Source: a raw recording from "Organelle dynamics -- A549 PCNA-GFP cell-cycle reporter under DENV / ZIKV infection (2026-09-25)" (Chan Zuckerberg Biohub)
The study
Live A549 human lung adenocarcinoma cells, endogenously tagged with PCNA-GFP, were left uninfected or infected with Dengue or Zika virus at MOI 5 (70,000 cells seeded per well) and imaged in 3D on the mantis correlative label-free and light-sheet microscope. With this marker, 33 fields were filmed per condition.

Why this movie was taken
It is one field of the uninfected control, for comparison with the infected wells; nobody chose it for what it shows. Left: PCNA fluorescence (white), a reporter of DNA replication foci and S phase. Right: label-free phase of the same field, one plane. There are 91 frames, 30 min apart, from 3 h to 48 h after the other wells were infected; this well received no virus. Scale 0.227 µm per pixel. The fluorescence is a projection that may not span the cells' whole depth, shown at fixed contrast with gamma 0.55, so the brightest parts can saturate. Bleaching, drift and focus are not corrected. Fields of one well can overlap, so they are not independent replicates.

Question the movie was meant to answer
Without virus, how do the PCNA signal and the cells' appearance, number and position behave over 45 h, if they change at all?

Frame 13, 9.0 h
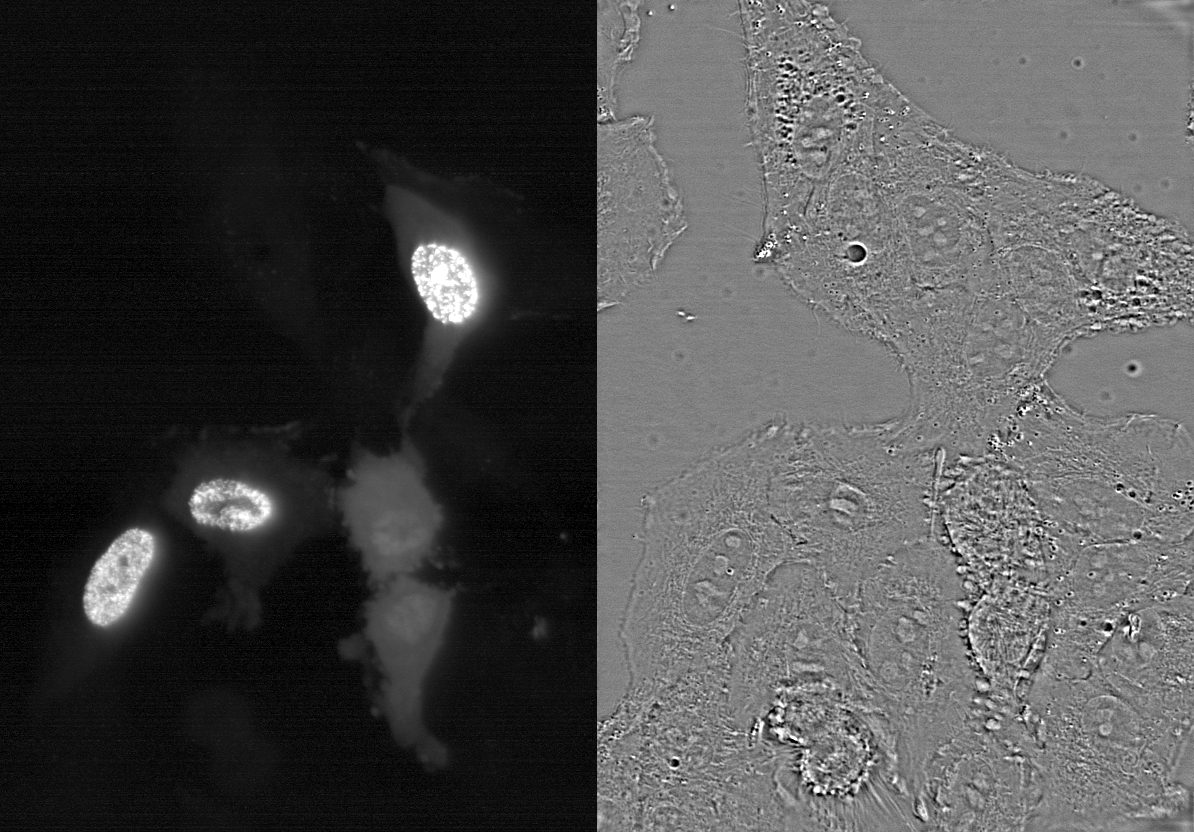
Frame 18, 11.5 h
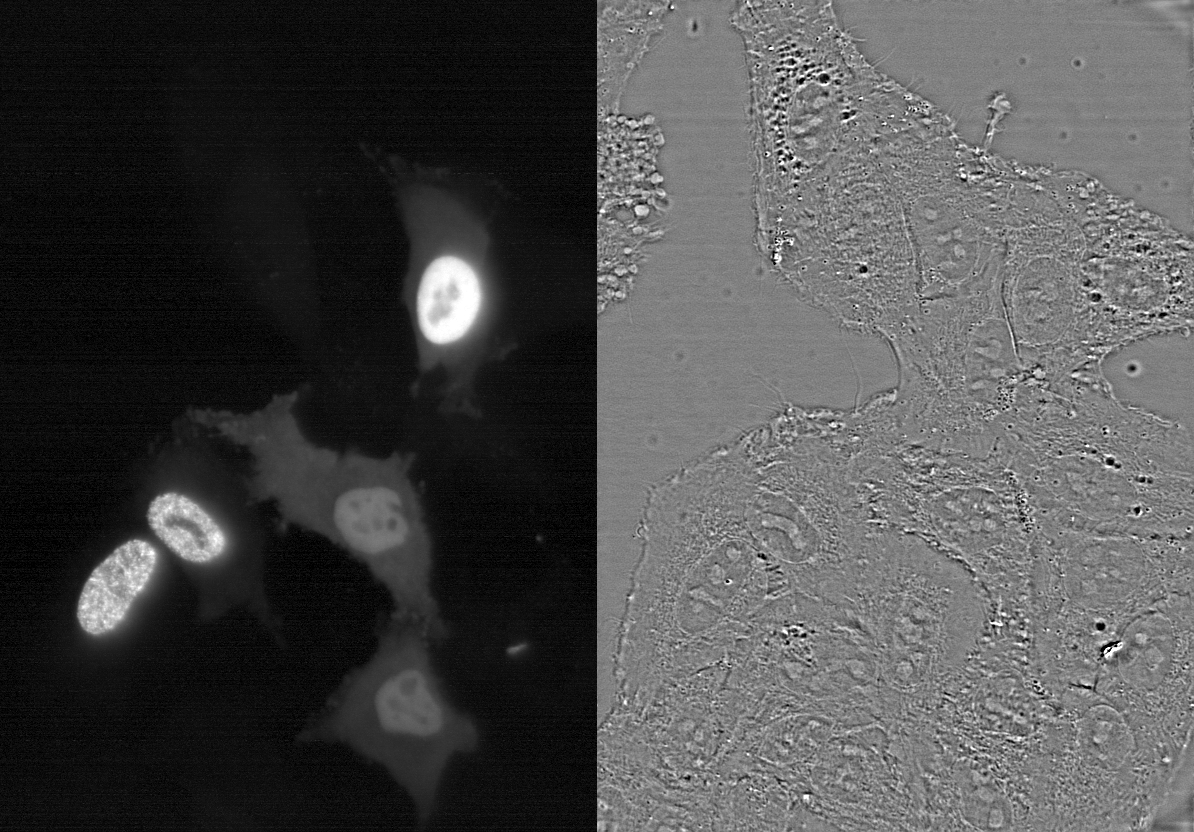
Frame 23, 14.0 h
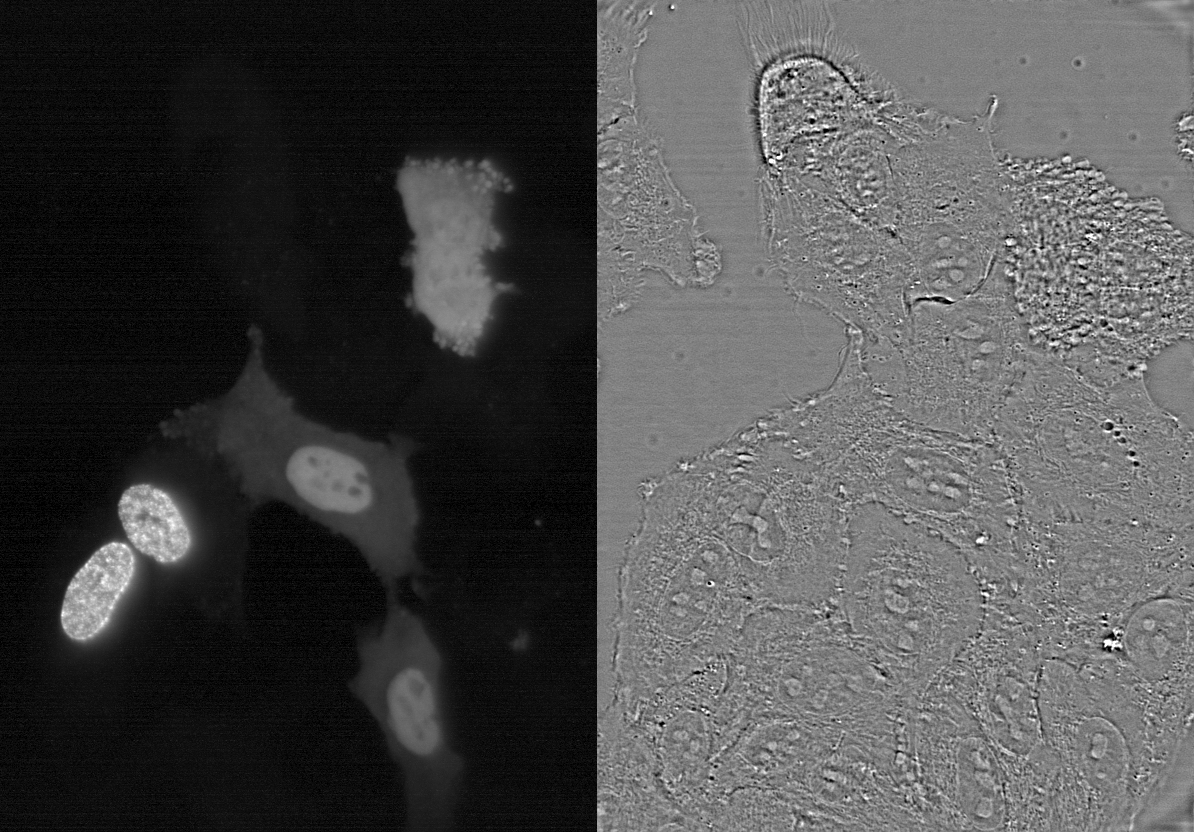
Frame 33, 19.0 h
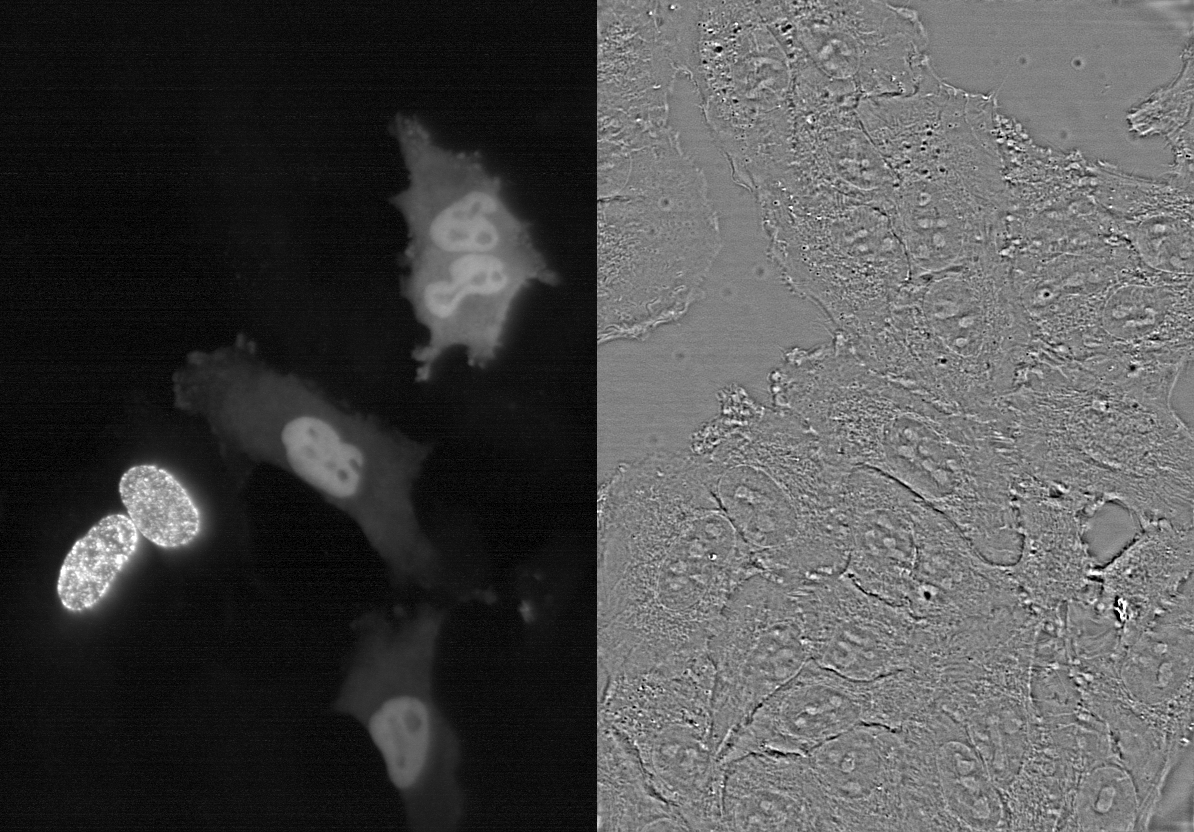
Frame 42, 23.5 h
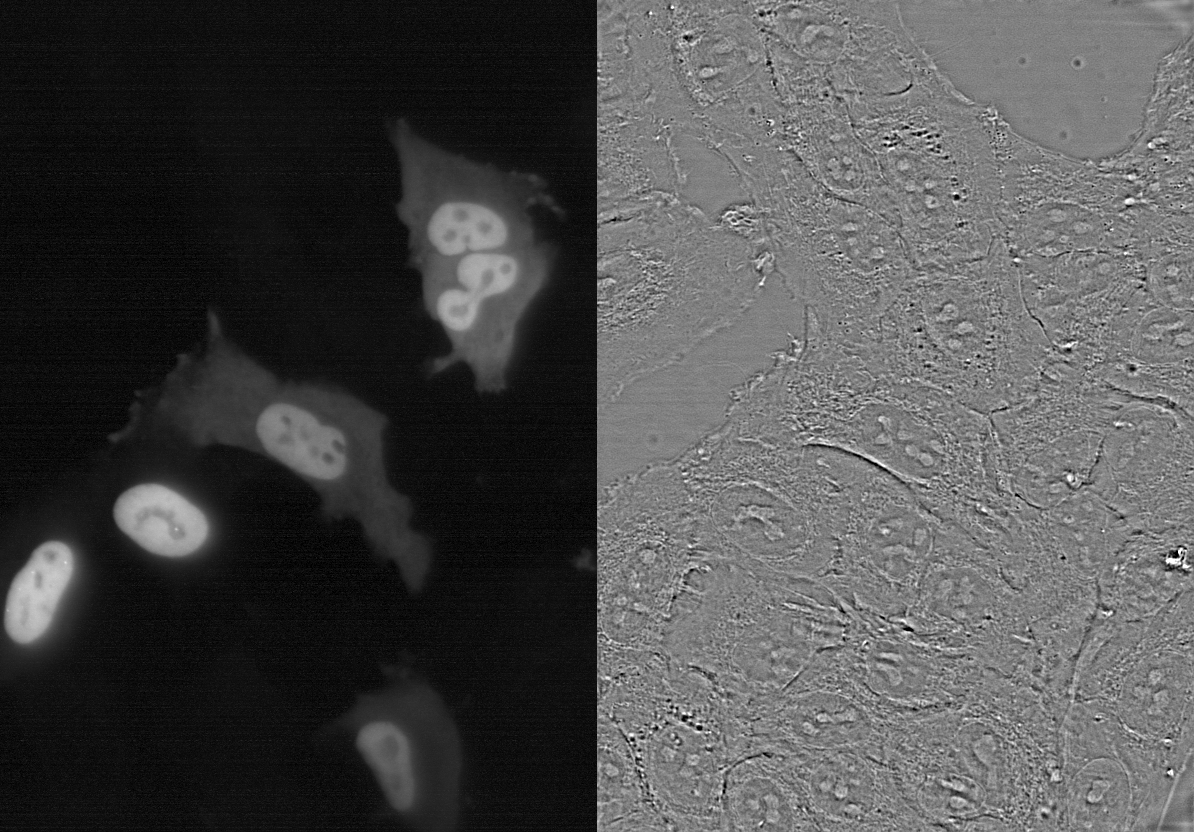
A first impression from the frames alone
Two sisters wait about 28 h in G1, far apart, then enter S within about an hour of each other. Both nuclei stay smooth from the 9 h division. Foci appear at 36.5-37 h in the elongated sister and by 37.5 h in the lower one. The sisters lie in different neighbourhoods and other labelled cells leave G1 in 6-12.5 h, so a shared local cue is less likely. A timer or dose set in the mother, such as p21, mitogen memory or damage, could run down equally in both. The mother had an unusually large nucleus and a G2 of about 3 h, which hints at damage or abnormal ploidy. A field-wide trigger such as confluence or medium change remains possible. This is one sister pair, so coincidence is not excluded.

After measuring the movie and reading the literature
Sister cells pause 28 hours, restart almost together
Two sister lung cancer cells both waited about 28 hours after their birth before copying their DNA and then began about half an hour apart, but of three sister pairs with a long wait whose outcome could be judged, only this one restarted together, so no shared timer is shown.

The claim that would matter, that sisters leave a long pause together, holds in 1 of 3 scorable pairs. The test it needs, all 33 fields with lineages, could not be run, and no channel reports a cause.

The observation itself is right. One labelled cell loses its last replication foci by about 5.5 h and divides at 8.5-9.0 h. Both daughters keep smooth nuclear PCNA for more than a day. Texture then jumps from 0.032 to 0.104 in the elongated sister by frame 69, with a faint rise at frame 68, and from 0.027 to 0.086 in the lower one at frame 70. G1 is 28.0 and 28.5 h, with the nuclei about 100 um apart at the switch.

Processing is unlikely to have made this. A projection that misses part of the depth could hide a few early foci and shift an onset by a frame, but not keep a nucleus smooth for 28 h and then fill it with lasting foci. Bleaching and focus would not switch two cells in different frames. G1 nuclei are not saturated. Sampling at 30 min means the 0.5 h gap could be nearly 0 or 1 h. Selection matters more: this pair was chosen because it was striking.

In five fields of one well, 11 sister pairs were followed from division to S in both cells; 6 of 11 differ by <=1.5 h and 2 of 11 by 7 h. Sisters are more alike than chance (p=0.004), but this leans on the index pair: without it p=0.08, and with two discordant bounded pairs added p=0.16. In field 0027 one sister entered S at 8 h while the other stayed smooth for >=39 h. A field 0138 pair gave 11.5 and about 29 h, provisionally, because one nucleus was out of view. Two other field 0138 pairs were paused in both sisters until the film ended, >=24.5 h and >=19 h: shared pausing, but exit unseen. Onsets elsewhere are spread, against a well-wide trigger.

The mother's nucleus was large but not exceptional: 3 of 13 other mothers were larger. Large mothers tended to have paused daughters (3 of 4 against 2 of 8), too few to mean much.

My inference is an inherited pause with noisy exit, close here by chance. Nearest is PMC5364389: correlated sister G1s, twin arrests and single arrests in RPE1. A549 pausing is known (PMC11876327), as are asynchronous sisters (PMC8703172). What is left is one unusually tight pair after a very long pause.

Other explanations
1. Coincidence of two pauses ending together (about 22%). For: the pair was picked for being striking; 14-18% of non-sister comparisons also agree within 0.5 h. Against: long G1s are uncommon here, so two independent ones near 28 h are less likely than that figure.
2. Precise inherited timer or dose (about 7%). For: the index pair, 0.5 h apart after 28 h. Against as a rule: only 1 of 3 scorable long-pause pairs fits.
3. Well-wide trigger near 37 h (about 5%). For: both cells switch at 37.0-37.5 h. Against: other onsets are spread (frames 53-89), and paused cells in fields 0138 and 0027 did not start then. No medium-change record available.
4. Shared local conditions (about 4%). For: same sheet. Against: about 100 um apart at onset; neighbouring pairs in field 0138 differ.
Large or abnormal mother as the cause of the pause is not a rival for timing but stays open: among mothers >=336 um2, 3 of 4 had a daughter with G1 >=19 h, against 2 of 8 smaller mothers with scored daughters; one-sided Fisher p about 0.15 by hand, not evidence.
Imaging or identity error: effectively excluded for the index pair.

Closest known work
Nearest: PMC5364389 (opened). Unperturbed RPE1 cells: sister G1 length correlates R=0.53, p21 R=0.81; of 64 mitoses 16% give twin G1 arrest and 14% single arrest, against <4.4% twin arrest by chance. Same: sisters share long G1s, some pairs discordant, PCNA readout. Differs: RPE1, p21 measured, many pairs. Left as new: one A549 pair with a roughly 28 h pause and 0.5 h exit difference; no new principle.
PMC11876327 (opened, passages): A549 and other p53-wild-type lung cancer lines, endogenous mRuby-PCNA; spontaneous, reversible p21-dependent quiescence; about 21% of A549 lower CDK2 activity after mitosis. Same cell line; the passages I read do not give sister exit timing.
PMC8703172 (opened, passages): 3T3 and prostate cancer sisters can decide asynchronously; 20-40% of 3T3 cells entering G0. Resembles the discordant pairs.
PMC7018508 (abstract only): cycle lengths correlate within lineage trees through inherited size and cycle regulators.

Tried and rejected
First segmentation run returned nothing, replaced in a check. Unusual mother: size (3 of 13 larger) and G2 length not unusual; the weak trend of large mothers with paused daughters is reported under rivals. Well-wide 37 h trigger: not supported. Identity swap or off-field gap of either index sister: not found. First onset guesses from sparse frames were corrected by a montage before final statistics.
Needed tests not run: sister vs non-sister G1 over all 33 fields with the archive's lineages (not available); p21, CDK2, 53BP1 and DNA content (no channel); infected wells (not opened).
Limits: onsets outside the index pair scored by eye; division times good to about 0.5 h; five fields of one well may overlap; field 0001 contributes two generations, so pairs are not independent; pairs leaving the field and the multi-nucleus division at the top of field 0355 were left out; 45 h of film favours short G1s.

